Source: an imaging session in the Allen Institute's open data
# A motor cortex neuron loses and regains the task while its neighbours stay active

For four minutes, one neuron in the motor cortex of a thirsty mouse brought a water spout to the animal's mouth on almost every attempt. Then the neuron faded, and for three minutes almost every attempt failed. With no change in the rules it came back within a single trial, produced 13 successes in a row, and later faded again.

The cortex around it did not fade. During both slumps two other cells were more active than they had been during success, and the mouse still licked when the spout came close. In this session failure looks like one cell taking less part in activity that carried on around it. That neuron also kept an odd schedule. Some of its strongest activity came just after the mouse stopped licking, when it could rarely earn anything.

## The circuit and the task

Layer 2/3 of motor cortex is a recurrent network that combines input from sensory cortex and thalamus and passes it to the deeper cells that command movement. A brain-computer interface gives one of its cells an artificial output. The animal is not told which cell was chosen, and has to find some action or internal state that drives it. In earlier work on this task, mice raised the chosen cell's activity within minutes while most surrounding cells changed little, and local connectivity changed with learning (Daie and colleagues, 2026 preprint).

Here, calcium signals from 19 hand-picked cells in one field of view were imaged 58 times a second, 150 µm deep in primary motor cortex, which is upper layer 2/3. The mouse was a three-month-old male carrying a Cas9 transgene. The records do not give the calcium indicator, the cell types, any gene edit, or the amount of earlier training. Eight cells gave signals well above noise, and the other eleven were weak.

After 103 seconds of recording with no task, the mouse performed 85 trials in 16 minutes. Each began with a tone. The fluorescence of one cell, the conditioned neuron, then set the speed of a spout travelling 7 mm towards the mouth. Arrival within 10 seconds was a hit, and a lick then released water. There were 51 hits and 49 rewards. The experimenter halved the gain between fluorescence and spout speed by trial 14, and cut it to 37% of its starting value at about trial 55.

Signals below are percentages above a cell's slowly varying baseline, and include some stray light from surrounding tissue. A burst is a distinct peak above 35%. No running, pupil or limb measurements were available, so licking is the only movement that can be named.

## The conditioned neuron works in runs and slumps

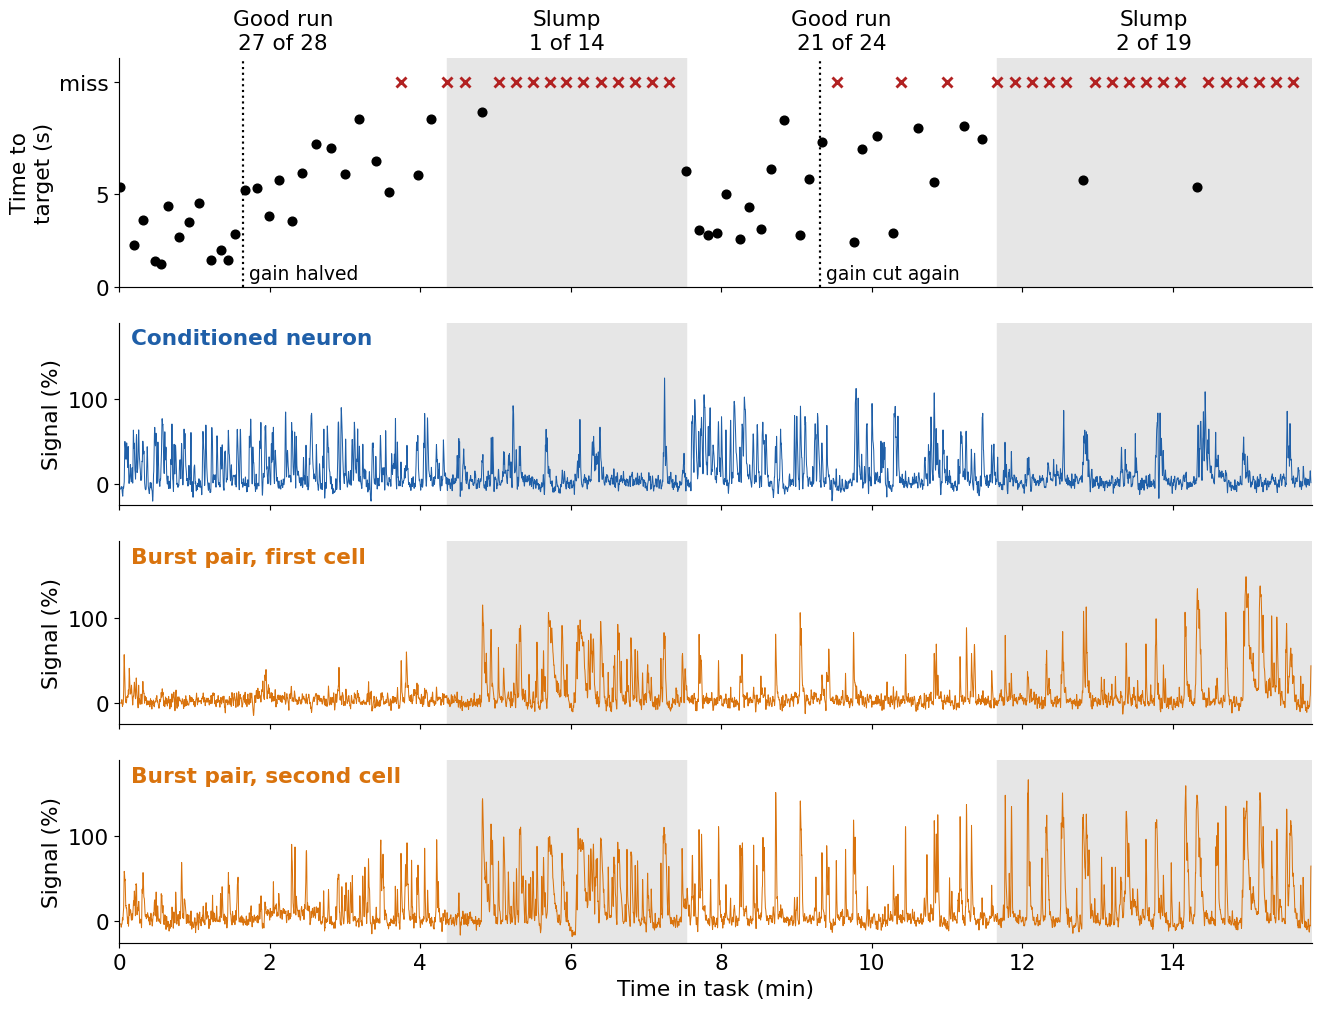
The session fell into four stretches of three to four minutes. The conditioned neuron delivered 27 hits in 28 trials, then 1 in 14, then 21 in 24, then 2 in 19. Its burst rate went from 17 a minute to 8, back to 14, and down to 7. Inside trials and away from licking the swing was larger: 20, 6, 15 and 5 bursts a minute. These stretches were marked after the fact, but the clustering is real. While the gain stayed at its middle value, the outcome switched between hit and miss only 6 times, against about 18 for the same outcomes in random order.

The two transitions had different shapes. The first decline was gradual, with trials lengthening before they began to fail. The recovery was abrupt. After 11 straight misses the neuron began bursting 4.6 seconds into trial 43, and 13 straight hits followed. No free water or easier setting preceded this, although the brain shifted by about 4 µm in the seconds before, so the mouse may have moved or been disturbed. Each slump began 12 to 15 trials after a gain cut, so the harder task may have provoked it, but the first recovery happened at the same gain as the first collapse.

The cell had not simply drifted out of focus. Its brightest burst in the first slump was 97% as bright as its brightest of the session, and its typical burst was only slightly smaller in slumps (60% against 67%). Mostly, bursts became rarer. Its resting fluorescence did fall by 8%, probably through drift, since several other cells dimmed with it. This mattered because the spout responded to absolute brightness. Restoring that baseline would have rescued 9 of the 30 misses in the slumps, leaving 21.

The mouse also still wanted water when it was near. On 7 of the 8 slump trials in which the spout travelled beyond 6 mm, it produced a bout of licks. The other 25 give no test, because licks register only when the spout is in reach.

In sensory tasks, mice are known to move between lasting performance states, which track arousal and uninstructed movement (Hulsey and colleagues, 2024). A similar change of state may have withdrawn this neuron's input. No such state was measured here.

## Two neighbours grow louder as the neuron drops out

The other 18 cells averaged 8 to 9% in the good runs and 10 to 11% in the slumps. That alternation came from two cells that burst together (correlation 0.78), called the burst pair here. The average of the remaining 16 just crept upward through the session. The first of the pair was almost silent during the opening run, at 1.4 bursts a minute. It rose to 12 a minute in the first slump, fell to 5 during the recovery, and rose to 7 in the second slump. Away from licking, its mean signal across the four stretches was 5, 20, 8 and 17%. Its partner's was 13, 26, 15 and 27%.

Steady drift cannot produce a rise, a fall and another rise, although the partner did brighten over the session, which probably inflates its later bursts. Two slumps are also only two observations. Among 18 cells, slow fluctuations unrelated to performance could match them this well by chance (p = 0.14 and 0.12 for the two cells). The pattern therefore describes this session and may not be a rule. The pair might even be two parts of one neuron, though the second often burst without the first.

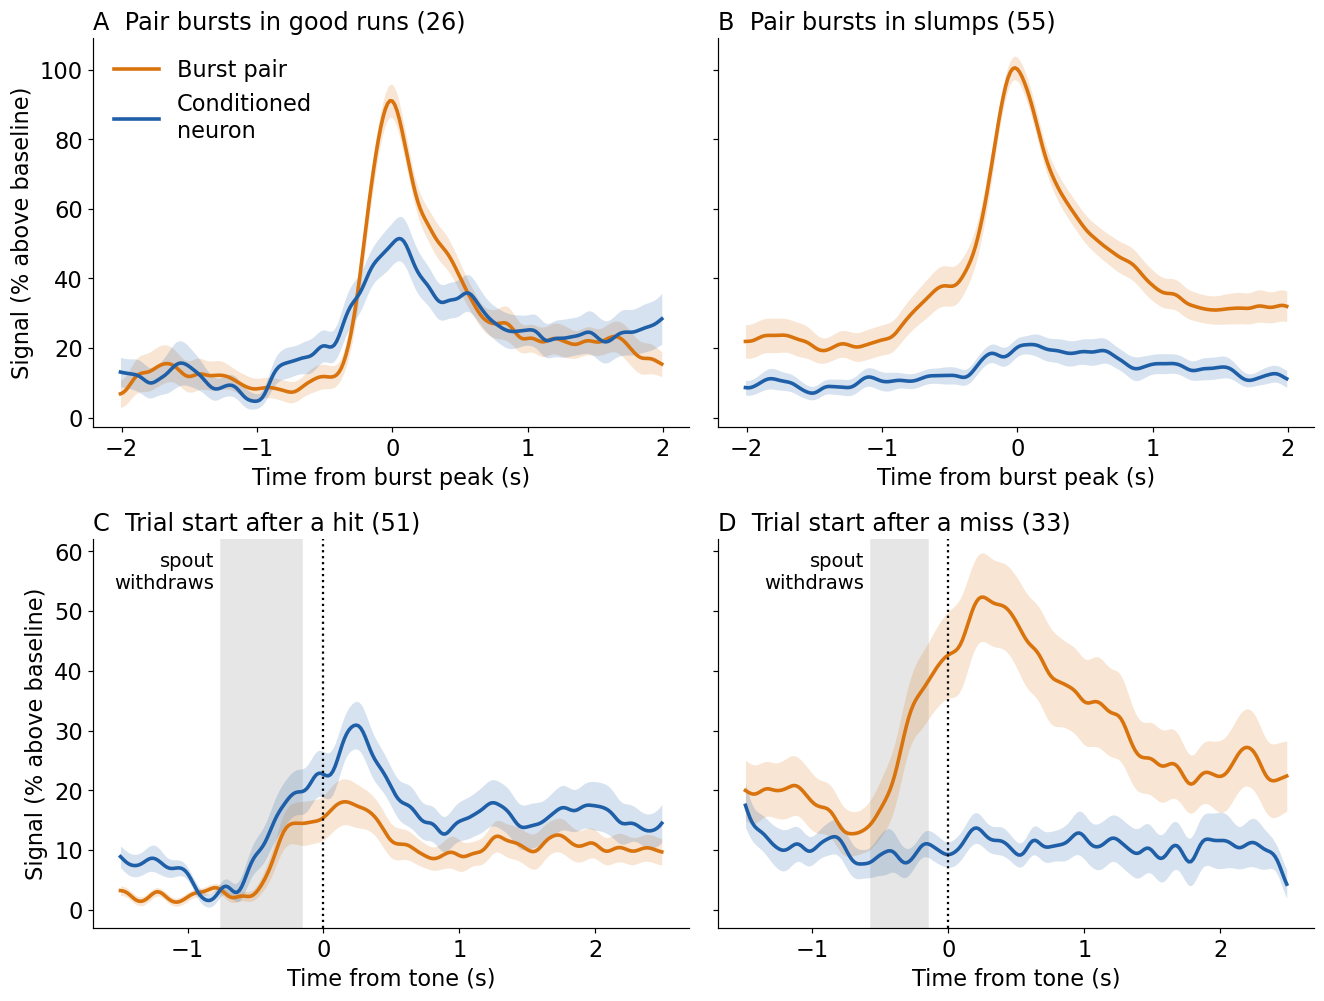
The conditioned neuron was not the pair's opposite. In good runs it usually burst with them, joining 21 of their 26 large bursts away from licking and averaging 40% around the peak (panel A; bands show standard errors). In slumps it joined 22 of 55 and averaged 18%, although the pair's bursts were at least as large (panel B). Some reduction is expected, since slumps are by definition times when this neuron did little, and in both states it joined about twice as often as chance. Indeed, the three hits in slumps were among the four slump trials on which the pair was most active. The three cells probably share an input, which in slumps seldom carried the conditioned neuron far enough.

The pair probably did not cause the first slump. Its surge began 28 seconds after the slump did, following two consecutive misses. One guess is that failure made the mouse try a different movement, or simply struggle, and that this drove the pair well and the conditioned neuron poorly. The two patterns may predate the task. The first cell of the pair averaged 23% in the recording made beforehand, as much as in the slumps, so its silence in the opening run may be the unusual part. In the last 25 seconds of that recording it stayed active while the conditioned neuron went silent.

## Good runs and slumps open their trials with different cells

The circuit did not wait for the tone. Nine of the 19 cells were already rising in the quarter second before it. The likely trigger was the spout, which began to withdraw to its starting point 0.4 to 0.8 seconds before the tone. The population response reached half its height 0.3 seconds after withdrawal began. It also followed the withdrawal on 17 trials when that came late, which argues against an internal timer. Motor noise or whisker contact could supply the signal.

Which cells answered changed with performance (panels C and D above). Around the tone, the conditioned neuron averaged 21% after a hit and 11% after a miss. The burst pair did the reverse, at 13% after a hit and 43% after a miss. Both differences exceeded those obtained by sliding the outcome sequence against the activity (p = 0.04 and 0.02).

This looks like a loop in which each success sets up the next, but a state lasting minutes could explain most of it. Nearly all misses fell within slumps, and only ten trials separate the last outcome from the prevailing state. A hit followed 82% of hits and 24% of misses, yet the outcome three trials back predicted success just as well (82% and 19%). The pair's activity sorted just as sharply by the outcome of a trial still to come (15% against 43%). Of four hits that broke a string of misses, only one was followed by another.

A smaller effect of the last trial remains possible, though it need not be a memory. The pair was already more active before the spout moved on trials after a miss, and its further rise was not reliably larger. The spout also withdrew from farther away after misses, and only after hits did the task wait for the conditioned neuron to be quiet.

## The conditioned neuron is active on both sides of licking

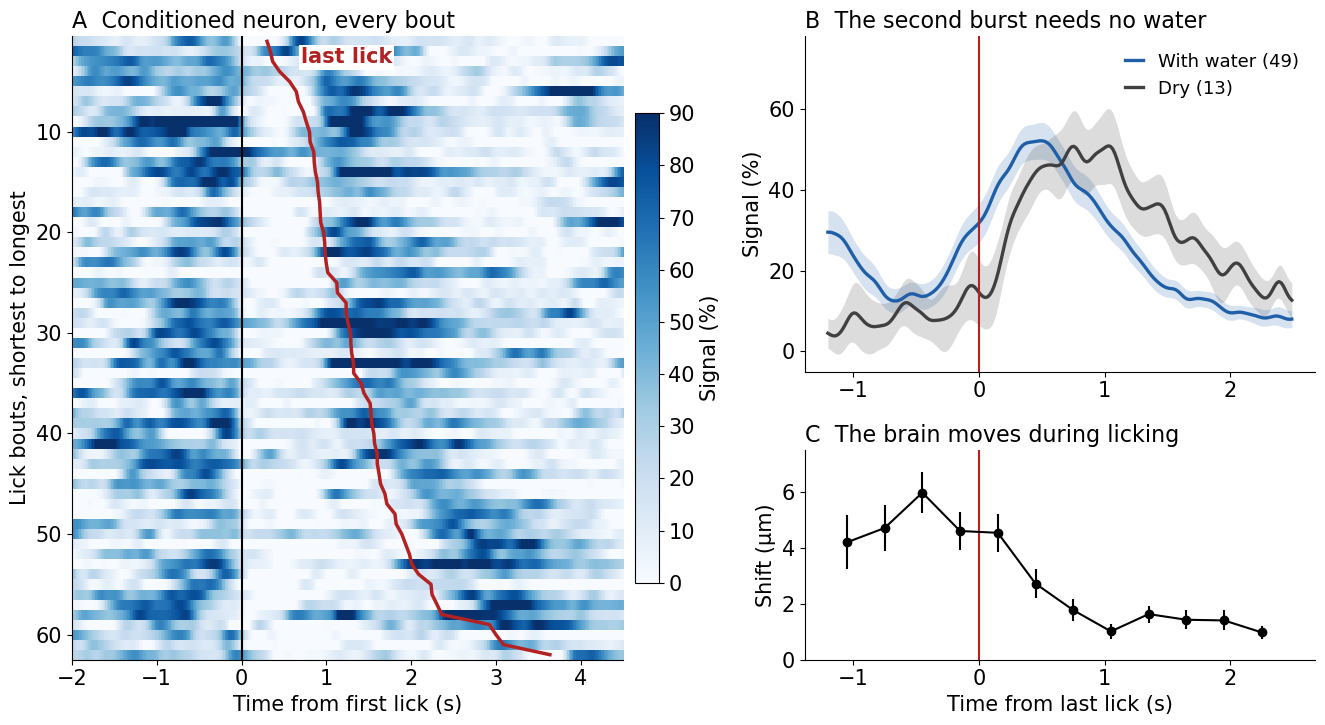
The mouse produced 62 bouts of licking, typically 1.3 seconds long. The conditioned neuron averaged 44% in the second before a bout, 11% during it, and 46% in the second after it. Panel A shows the result, a pale gap that widens with the length of the bout.

The first burst is partly built into the task, because it is what brings the spout within reach. It does not seem to be a necessary preparation for licking. Before four bouts that began with the spout long since parked, the neuron averaged only 9%.

The second burst is not built in. It followed 54 of the 62 bouts, against about half of comparable moments nearby, and peaked a median of 0.45 seconds after the last lick. Averaged on water delivery it would pass for a reward response. Yet it was just as large after 13 dry bouts as after 49 rewarded ones, 45% against 46%, though somewhat later (panel B). In the good runs, the 1.5 seconds after licking made up 16% of the time and held 33% of the neuron's signal.

The gap between the bursts is partly an illusion. Licking shifted the brain sideways by about 6 µm, compared with about 1 µm at other times (panel C), and the microscope corrected its aim only about once a second. When a sizeable correction arrived in mid-bout, the neuron's signal jumped from 4% to 17%, recovering roughly a third of what it had lost. The remainder could be a real pause or movement in depth. Depth probably contributed, since the microscope's noisy estimate of it shifted by about 2 µm during licking.

Brain movement does not explain the activity after the bout, which was equally strong whether or not the tissue had settled. The neuron's bursts fell by half in about a quarter of a second, too fast for the first to linger until then. One cell of the pair dimmed almost as much at the first lick and showed little rebound. So the conditioned neuron really is active as licking ends, whether it restarts then or was hidden throughout. A plausible guess is that it follows a movement that accompanies the start and end of drinking, such as a shift of posture or forelimb.

Whatever its cause, the gap had a small cost. On 21 trials where the mouse began licking well before the spout arrived, the spout slowed from a median of 2.5 to 0.5 mm per second. After equally fast moments without licking it kept about 2 mm per second. Reaching early interrupted the signal that was fetching the water and delayed it by about 0.8 seconds, though all 21 trials were still hits.

## One cell is on by default and signals by switching off

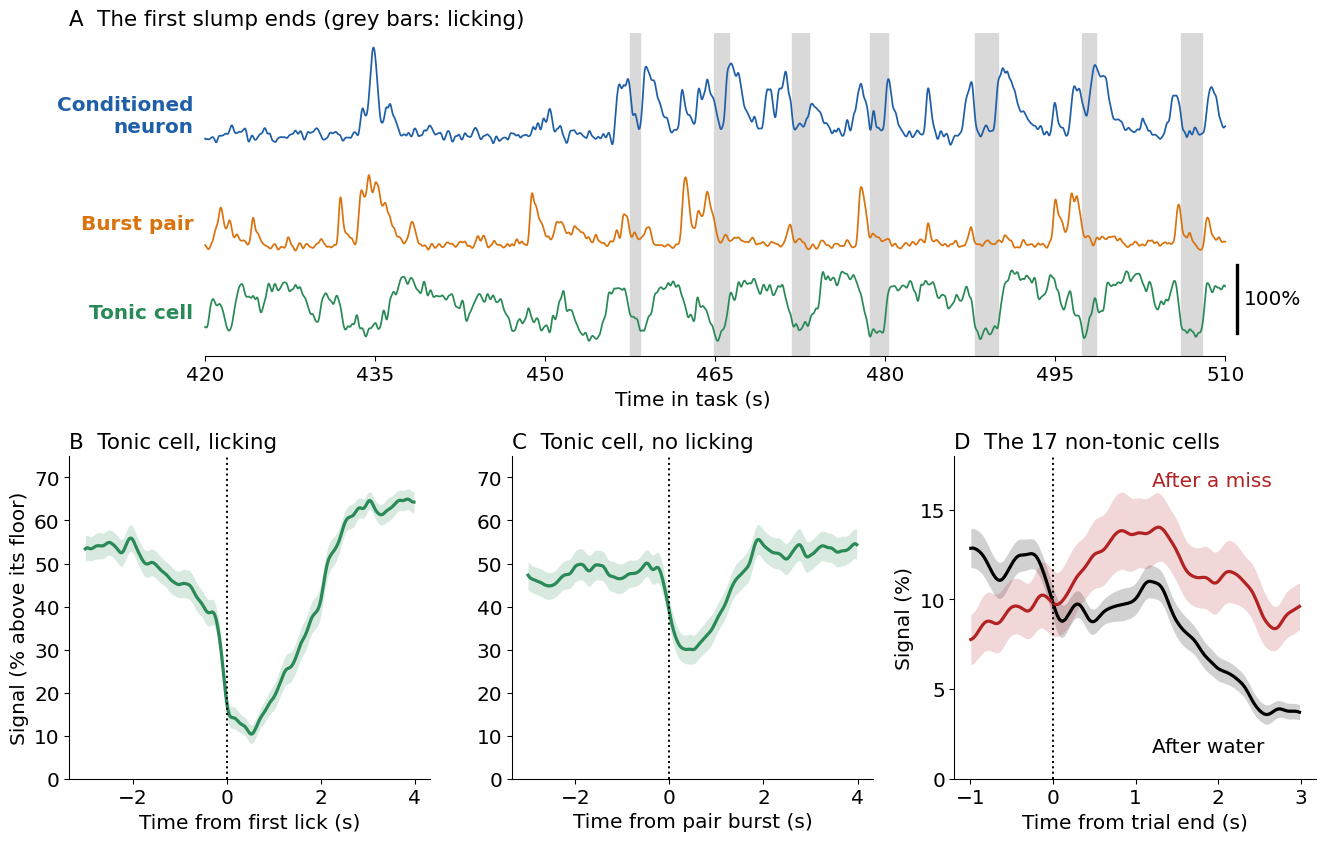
One cell behaved as the inverse of the rest. It spent 64% of the session on a plateau, typically about 64% brighter than its floor, and its events were dips. Measured from that floor, this tonic cell averaged 51% away from licking and 13% during it. It fell in 55 of the 62 bouts, on average beginning more than a second before the first lick (panels A and B).

Brain movement may steepen the final drop, but it is unlikely to be the whole explanation. Mid-bout corrections of the microscope's sideways aim did nothing to restore this cell. It also dipped when no licks were detected, falling from 49% to 32% across 72 bursts of the pair (panel C). Away from licking it was weakly anticorrelated with 16 of the other 18 cells, and it had been similarly opposed to most of them before the task began. Stray light from surrounding tissue would produce the opposite sign. One further cell was a weaker companion, correlating with it at 0.39.

A plausible mechanism is steady firing interrupted by inhibition, or by a loss of drive, when the local network becomes active. There is a precedent in whisker motor cortex, where layer 2/3 neurons hyperpolarise and fire less as whisking starts (Sreenivasan and colleagues, 2016). This could be such a cell, or an inhibitory neuron whose pauses release its neighbours. The recording cannot tell which.

## Drinking is followed by a lull

Water itself left little immediate mark. None of the 19 cells distinguished rewarded from dry bouts in its average signal during licking or in the following second, although 13 dry bouts would reveal only large differences. Five cells were brighter than usual during licking and five were dimmer, and the abrupt changes among the weak cells are probably tissue movement. The clearest lick-related excitation built slowly, in one cell that rose from 9% to 23% over the first second and climbed higher in longer bouts.

A difference between outcomes emerged later (panel D above). Two to three seconds after water, the 17 cells other than the tonic cell and its companion averaged 4.5%. That was about half their session mean, and compared with 10% at the same time after a miss (p = 0.002). Seven cells fell reliably below their own averages, while the tonic cell rose to 68%, against 50% after a miss.

The simplest guess is that the mouse sat still after drinking and kept moving after failing. If so, this patch of cortex carries the outcome through what the body does next, with no need for a dedicated reward signal. Most misses brought no licks, so the lull may follow licking rather than water. Because misses clustered in slumps, part of the contrast may also belong to the slower state.

## The recovery left no lasting gain

At the same middle gain, the median trial took 6.1 seconds before the first slump and 3.7 seconds after it. Taken alone, that looks like learning. But the neuron's mean signal within trials was 24% over the first 13 trials, 14% over the next 15, and 22% over the first 12 of the recovery. Within trials it had only returned to its starting level. Counting the time between trials too, it did overshoot, from 17% at the start to 24% in the recovery, but it was back to 15% over the next 12 trials. Before the task began it averaged 20%, compared with 18% in the good runs and 14% over the whole task.

That earlier activity would have done the job. Fed through the hardest setting, it would have delivered the spout in 78% of ten-second stretches, or 66% after matching baseline brightness. The mouse actually achieved 35% at that setting, with 9 hits in 12 trials before the second slump and 2 in 19 during it. The earlier recording was brief and may have caught a restless moment, but it suggests that the good runs were close to this neuron's ordinary level and the slumps were the departure.

The feedback may also have been a poor teacher. The threshold for moving the spout lay close to the neuron's resting brightness, so measurement noise alone pushed the spout forward. On 15 trials with no burst at all, it still travelled a median of 3.5 of its 7 mm. The mouse could have sensed progress while its conditioned neuron did next to nothing.

One short session cannot contradict the learning found across many mice. It does show how much performance can change without any lasting gain in the conditioned neuron. The cell could burst strongly in every stretch, and success depended mostly on how often it did, perhaps as the animal's state changed.

